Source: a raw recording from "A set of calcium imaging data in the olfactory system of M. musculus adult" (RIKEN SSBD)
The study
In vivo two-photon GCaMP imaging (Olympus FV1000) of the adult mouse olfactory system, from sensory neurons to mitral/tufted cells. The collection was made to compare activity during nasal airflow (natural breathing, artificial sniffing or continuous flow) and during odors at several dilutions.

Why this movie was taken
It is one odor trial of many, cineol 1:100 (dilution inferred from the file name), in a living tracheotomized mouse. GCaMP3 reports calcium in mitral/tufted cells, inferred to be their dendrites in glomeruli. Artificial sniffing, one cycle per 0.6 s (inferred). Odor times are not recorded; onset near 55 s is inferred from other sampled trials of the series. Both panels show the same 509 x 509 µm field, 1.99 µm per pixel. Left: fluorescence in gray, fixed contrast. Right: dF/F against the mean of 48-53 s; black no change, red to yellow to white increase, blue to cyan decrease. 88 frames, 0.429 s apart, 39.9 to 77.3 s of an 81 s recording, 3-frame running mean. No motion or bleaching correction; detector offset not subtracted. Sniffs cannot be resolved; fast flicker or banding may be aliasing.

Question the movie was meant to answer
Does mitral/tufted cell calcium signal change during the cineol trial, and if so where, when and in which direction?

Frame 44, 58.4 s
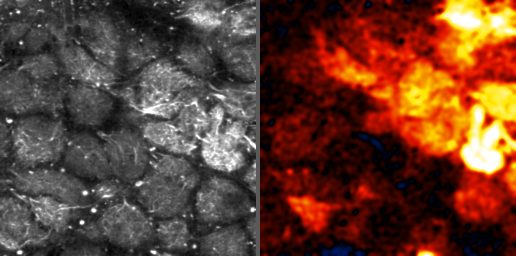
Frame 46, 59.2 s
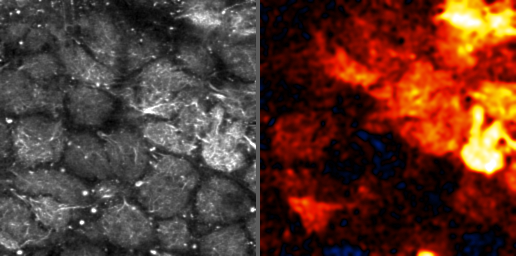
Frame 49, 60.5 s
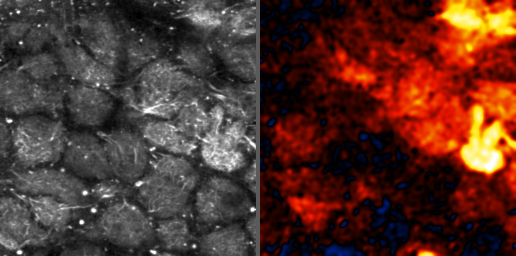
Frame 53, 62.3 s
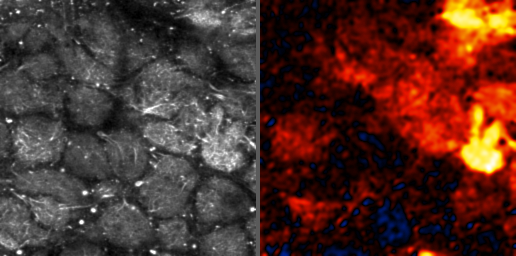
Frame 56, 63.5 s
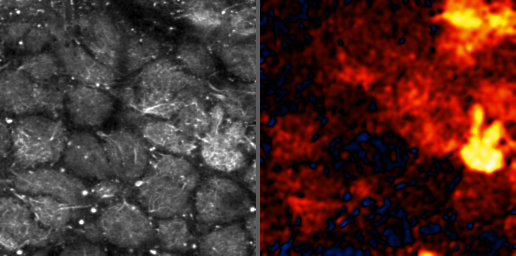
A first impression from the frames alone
A weak cineol responder that starts late, hardly adapts and outlasts every strong responder. The mitral/tufted tufts of this glomerulus become weakly raised from about 56.7 s and hold that level while other responders lose half or more of their rise. They are still raised at 68.3-69.6 s, after the strong responders have collapsed, with a trace left at 71.7 s. If the tail were only GCaMP3 decay, a small rise should fade into noise sooner than a large one, and the row-by-row scan can shift timing by no more than one frame. Slow unbinding from a low-affinity receptor, persistent tuft depolarization or weak feedback inhibition are possible causes, all inferred. A slow, tonic, lingering channel beside phasic ones would let the bulb signal recent odor after it has gone.

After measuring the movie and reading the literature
One weak smell cluster fades slowly after odor
In three of three repeats of one smell in one mouse, one weakly responding cluster in the brain's smell centre held a steady signal for about 12 seconds and then faded over a few seconds, proportionally more slowly than seven other responding areas, which resembles slow responses already published.

The tests that would identify a cause could not be run: there is no odor trace, input imaging, blank, dilution series or second mouse. What follows is about calcium kinetics in one field.

Most responding regions answer cineol with a peak near 56.2-57.1 s, adapt, and switch off at about 68 s. The strand-bearing glomerulus at the far left rises by about 20%, holds that level, and fades slowly. Its late/early ratio is 0.85, 1.15 and 1.16 in trials 4, 5 and 6; the seven other measurable regions give 0.16-0.55. At 68.2-69.7 s it keeps 49%, 78% and 50% of its pre-offset signal, while none of the seven keeps more than 14% on the same pre-odor baseline. So the difference holds in 3 of 3 trials and in 1 of 8 regions. Its half-fall comes at 69.0-69.7 s, theirs at 67.5-68.3 s.

This is not simply a small signal fading slowly. The upper-left region has the same pre-offset size and keeps essentially nothing. Seven response templates scaled to the target with its own noise never reached the observed tail in 14,000 runs per trial. Subtracting the surround leaves plateau and tail. The tail is present in dim and bright pixels and in all quadrants. The running mean blurs all regions equally, by about one frame, and cannot produce it.

Several measurements narrow the claim. The late start is not secure: 3 sd is crossed at 55.8-56.2 s, and in two trials the half-rise matches the upper-right neuropil. In absolute dF/F the finger-bearing glomerulus is about as bright or brighter just after offset, and the target clearly exceeds it at 70.8-72.3 s in only two of three trials. Decay constants scatter, 2.1-6.9 s per trial. An even weaker glomerulus and the finger rim also linger, so the target is not alone.

The cause is inferred. Nearest is PMC8059884: glutamate onto mouse mitral/tufted dendrites can be tonic or return slowly after offset, differs between glomeruli for one odor, and correlates with calcium. In 15 s odors, mitral cells and glomerular interneurons may be stable or slow while tufted cells adapt (PMC4219419). Persistent excitatory drive is my first choice at about 50%; residual odor and postsynaptic persistence remain open.

The record has no paper text and the likely source was not reachable, so I cannot say whether it plots this glomerulus. What is left as new is one repeatable cineol example of a known kind. A role in signalling recent odor is untested.

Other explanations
1. Residual odor in mucus or tubing read by a sensitive receptor, about 25%. For: would prolong some glomeruli only. Against: high sensitivity would be expected to give a larger or adapting response at 1:100, unless weakly labelled or inhibited. Needs an odor trace and dilutions; not testable.
2. Postsynaptic persistence or slow calcium removal in these tufts, about 20%. For: PMC4219419 finds mitral cells and glomerular interneurons stable or slow while tufted cells adapt. Against: cell type unresolved; not testable here.
3. GCaMP3 decay of an ordinary small response: rejected as sole cause by injection (0 of 14,000 runs in each trial) and the amplitude-matched UL region. Local differences in indicator level could still alter decay; not measured.
4. Out-of-focus or neuropil spill: rejected; surround-subtracted rise 0.12-0.18 at 62-67 s, tail 0.08-0.16.
5. Motion, focus, drift: under 3%. Drift persists to 77 s while the signal falls away; tail is seen in all quadrants; drift-reference subtraction leaves 0.60/0.88/0.54.
6. All small responses are slow: rejected as a rule; UL at the end of odor, and the left-upper glomerulus (peak 0.15-0.17, to 0-0.02), are not. Yet G175, also small, is slow.
7. Chance spontaneous event: unlikely, 3 of 3 trials; trial 6 has one spontaneous rise of about 0.05 near 47 s in the target.

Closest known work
Nearest opened: PMC8059884. Same: mouse mitral/tufted dendrites in glomeruli, tonic, facilitating and prolonged signals returning slowly after offset, differing between glomeruli for one odor. Differs: mainly glutamate, 2-4 s odors, other odors. Left as new: only this cineol example, about 12 s long, in one field.
PMC4219419 (opened): 15 s odors; tufted cells adapt, mitral cells and interneurons stable or slow-rise/slow-decay. Differs: cell bodies.
PMC5951802 (opened): glomerular habituation, average decline until offset; no lingering glomerulus in passages read.
PMC7073388 (opened): glomerular decay times, homologous pairs similar.
PMC8127944, PMC3610170 (opened): glomerular dynamics with plumes and sniffs; no specific match in passages read.
PMC3578271 (opening of abstract only): juxtaglomerular cells code onset and offset.
Patterson et al. 2013, cited in PMC8059884; its 'odor afterimage' title is recalled and the paper was not found: a lead only.

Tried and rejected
Rejected: indicator decay alone, matched amplitude, surround spill, motion and strand edges. Not upheld: late onset. Narrowed: 'outlasts every strong responder' is true as a fraction in 3 of 3 trials, but in absolute dF/F clearly in 2 of 3 against the finger glomerulus.
Processing: the 3-frame running mean (1.3 s) blurs onset and offset by about one frame for every region alike, so it cannot make one region's tail seconds longer. Light smoothing, 8-bit gray and gamma cannot select this region; detector offset scales dF/F, not normalised kinetics. A single optical plane can blend tufts and interneurites. Baseline choice moves the trial 4 tail from 0.49 to 0.61 without changing the result. The excerpt ends at 77.3 s, which limits tau. Exponential fits failed for the triangle. The cineole literature search was refused.

